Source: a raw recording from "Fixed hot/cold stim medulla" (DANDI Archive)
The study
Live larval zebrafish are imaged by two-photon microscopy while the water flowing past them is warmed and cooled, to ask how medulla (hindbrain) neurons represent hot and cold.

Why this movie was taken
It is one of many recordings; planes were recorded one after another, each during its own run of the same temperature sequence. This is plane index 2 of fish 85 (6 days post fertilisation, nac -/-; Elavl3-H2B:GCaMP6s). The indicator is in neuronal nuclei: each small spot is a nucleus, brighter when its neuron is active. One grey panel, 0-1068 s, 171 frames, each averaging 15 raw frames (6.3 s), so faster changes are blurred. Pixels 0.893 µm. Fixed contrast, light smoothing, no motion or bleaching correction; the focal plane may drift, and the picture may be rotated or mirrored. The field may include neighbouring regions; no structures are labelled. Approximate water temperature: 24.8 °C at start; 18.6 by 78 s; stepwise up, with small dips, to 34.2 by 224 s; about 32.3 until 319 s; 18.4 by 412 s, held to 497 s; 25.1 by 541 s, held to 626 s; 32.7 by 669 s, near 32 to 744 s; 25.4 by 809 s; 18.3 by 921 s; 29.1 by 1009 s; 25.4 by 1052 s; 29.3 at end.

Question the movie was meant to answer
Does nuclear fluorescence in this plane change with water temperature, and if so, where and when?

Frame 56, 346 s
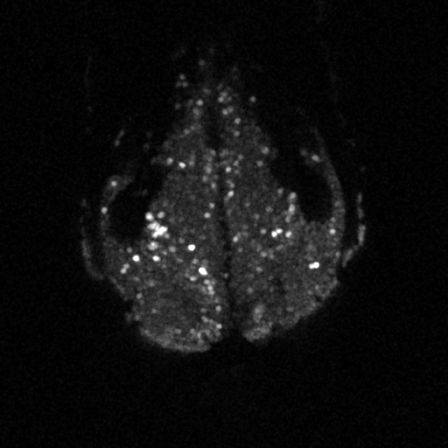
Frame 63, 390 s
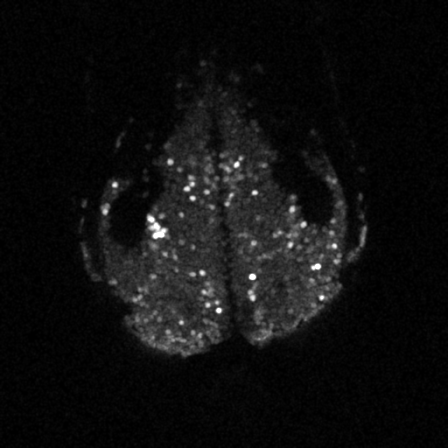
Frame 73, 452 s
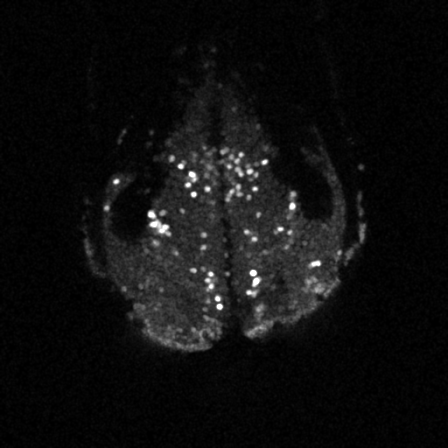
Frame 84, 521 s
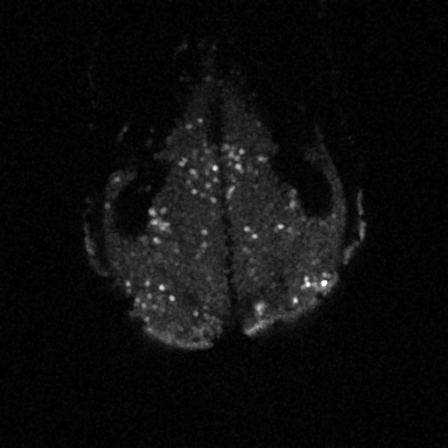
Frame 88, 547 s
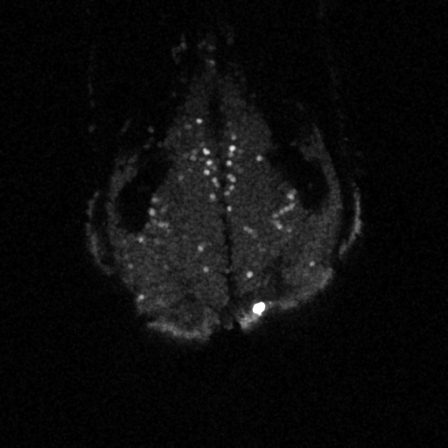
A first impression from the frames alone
The hollow-side core's state near 25 °C depends on the direction of approach, so it is hysteretic rather than simply bright at both extremes. Seen: the core stays intense as the water cools from hot through about 25 °C in both full coolings (333-390 s and 792-880 s, including the 823-854 s plateau, where it dims only slowly). It dims when water warms from cold towards 25 °C (515-547 s and again at 986 s) and stays weak through the 25 °C hold at 547-609 s. The notes read this as 'bright hot and cold, weakest near 25 °C', but the same temperature gives two different levels. Inference: the cells may carry thermal history, such as a slow trace of recent heat or a cooling signal added to cold drive, or warm and cold cells may be mixed with slow decay. Caveat: the plane at 547-609 s is displaced, but the dimming at 515-521 s and 986 s happens in similar tissue.

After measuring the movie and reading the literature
Hindbrain cells dim sharply when cold water warms
A small cluster of hindbrain nuclei in one larval zebrafish is brighter while water cools past about 21 °C than while it warms past it, but tissue drift and uncertain temperature timing track the same cooling and warming, so a real memory or direction signal is not established.

The decisive comparison cannot be made in this movie. To show that these cells remember how they reached a temperature, cooling and warming frames must match in both temperature and depth. None of the eight rising frames at 20-24 °C has a falling frame with the same drift, because the tissue itself moves with warming and cooling.

The pattern is nevertheless real in the pixels. A compact cluster beside the lateral hollow stays bright as water cools and dims as cold water warms. In 8 of 8 overlapping regions, both coolings exceed all three warmings near 20-23 °C. Core amplitude is about 1.02 against 0.56 at recorded 20-22 °C. The dimming on warming is not simply lost focus: at matched lateral drift, four of four testable rising frames give 0.43-0.68 against 0.91-0.97 on cold holds, and the same nuclei are resolved. But it is not peculiar to the core. Most bright nuclei in the plane dim similarly on warming (medians 0.63 and 0.45).

Near 25 °C, where the reader placed the claim, evidence is weaker. Much of the hold is displaced. The comparison plateau is 0.7-1.0 °C colder and still cooling, and the mirror cluster reaches similar values by either route (0.67 and 0.69).

Does the loop need a cooling signal? Without drift in the model it seemed so: held-out R2 rose from 0.31 to 0.80. With drift included, static hot-and-cold tuning does nearly as well for the core (0.73 against 0.76), and likewise for A and C. Only E clearly gains (0.48 to 0.84), yet E follows drift closely (r -0.82) and touches other nuclei. A 10-15 s error in the approximate temperature record would also close the 20-24 °C loop in A, N and the right cluster. Dimming begins after recorded warming, which does not require such an error but cannot exclude it.

A slow trace of heat is disfavoured, because lingering heat or cold drive should keep cells bright early in warming; instead they dim within about 18 s. No positive test supports lasting memory. A mixed population with some cooling drive or warming suppression remains possible, about even odds; its cause and cell types are untested. Averaging (6.3 s) is too brief alone to create the loop; uncorrected projection of depth changes into one plane could enlarge it.

One of five other movies, the next plane of the same fish, shows a similar loop near 21 °C; no second animal confirms it. The nearest paper opened, PMC12151342, reports derivative-dependent swimming in larvae, not this cluster. Slow symmetric staircases with volumetric imaging and a probe at the head would decide.

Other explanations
1. Drift/focus linked to thermal history: now the strongest rival. Static tuning plus drift fits the core almost as well as direction tuning (0.73 v 0.76). Drift alone is poor (0.18) and does not explain dimming at matched lateral drift (4/4). Lateral drift is only a proxy for depth. Contributor 0.7; sole cause 0.1.
2. Temperature timing error of 10-15 s: closes most of the loop in A, N and the right core, not E (0.79 v 0.47 at -10 s) and not the left core at 24-26 °C (0.79 v 0.43, rise n=2). Onsets do not require it. Contributor 0.4; with static tuning and drift together, about 0.4 that no direction signal is needed.
3. Separate warm-only and cold-only cells with slow indicator decay: decay alone predicts a bright start to warming; the core instead falls from 0.88 (497 s) to 0.53 (515 s). As the whole cause 0.04. Different cells overlapping in the touching core is likely (second lobe by A and E seen at 365-410 s).
4. Whole-plane state or optical change: neuropil fell 8-15%, but most bright nuclei dimmed too (median 0.63, 0.45). A widespread off-response of cold-active cells is likely; pure indicator brightness below 0.05.
5. Swimming or arousal: no behaviour trace, untested; 0.05.
6. Slow heat trace or bistability: no positive test; the core decays on the post-cooling plateau (0.86 at 811 s to 0.65 at 855 s) and partly recovers by 622 s after warming (0.42), though both are confounded by drift.

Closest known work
Nearest opened: PMC12151342 (passages only). Larval zebrafish; swim generation depends on the derivative of temperature, and previously identified neurons combine temperature and behaviour. Same: species, Elavl3-H2B:GCaMP6s background, sensitivity to change. Differs: behaviour and model predictions; no recording of hot-and-cold medulla nuclei on warming and cooling limbs.
PMC4843090 (opened, passages only): insect cold receptors excited by cooling and inhibited by warming; cold-warm projection neurons exist. Same logic, different animal.
PMC10624821 (search abstract only, not opened): fly second-order neurons with ON transients to heating or cooling.
Memory-only leads, untested: zebrafish hindbrain heat ON/OFF cells; mouse spinal cold-change coding.
Left as new: only the place, a lateral hindbrain cluster active at both extremes with a possible direction component, in one fish.

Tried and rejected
Earlier reading that direction coding was needed for the whole core: withdrawn after adding drift covariates. E as a clean cooling cell: downgraded, as it follows drift (r -0.82). Hollow area as depth gauge: noisy. Automated survey across planes: noisy (between-cycle correlation 0.07 in the main plane, 0.19-0.49 elsewhere). Nucleus N models: best held-out R2 0.10. Fish 92 groups rejected as repeats. Registration failed in a check and a check ended without output; rewritten in a check. Not possible here: depth stack, single-nucleus separation in the touching core, behaviour, probe at the head, drift-matched fall/rise comparison.

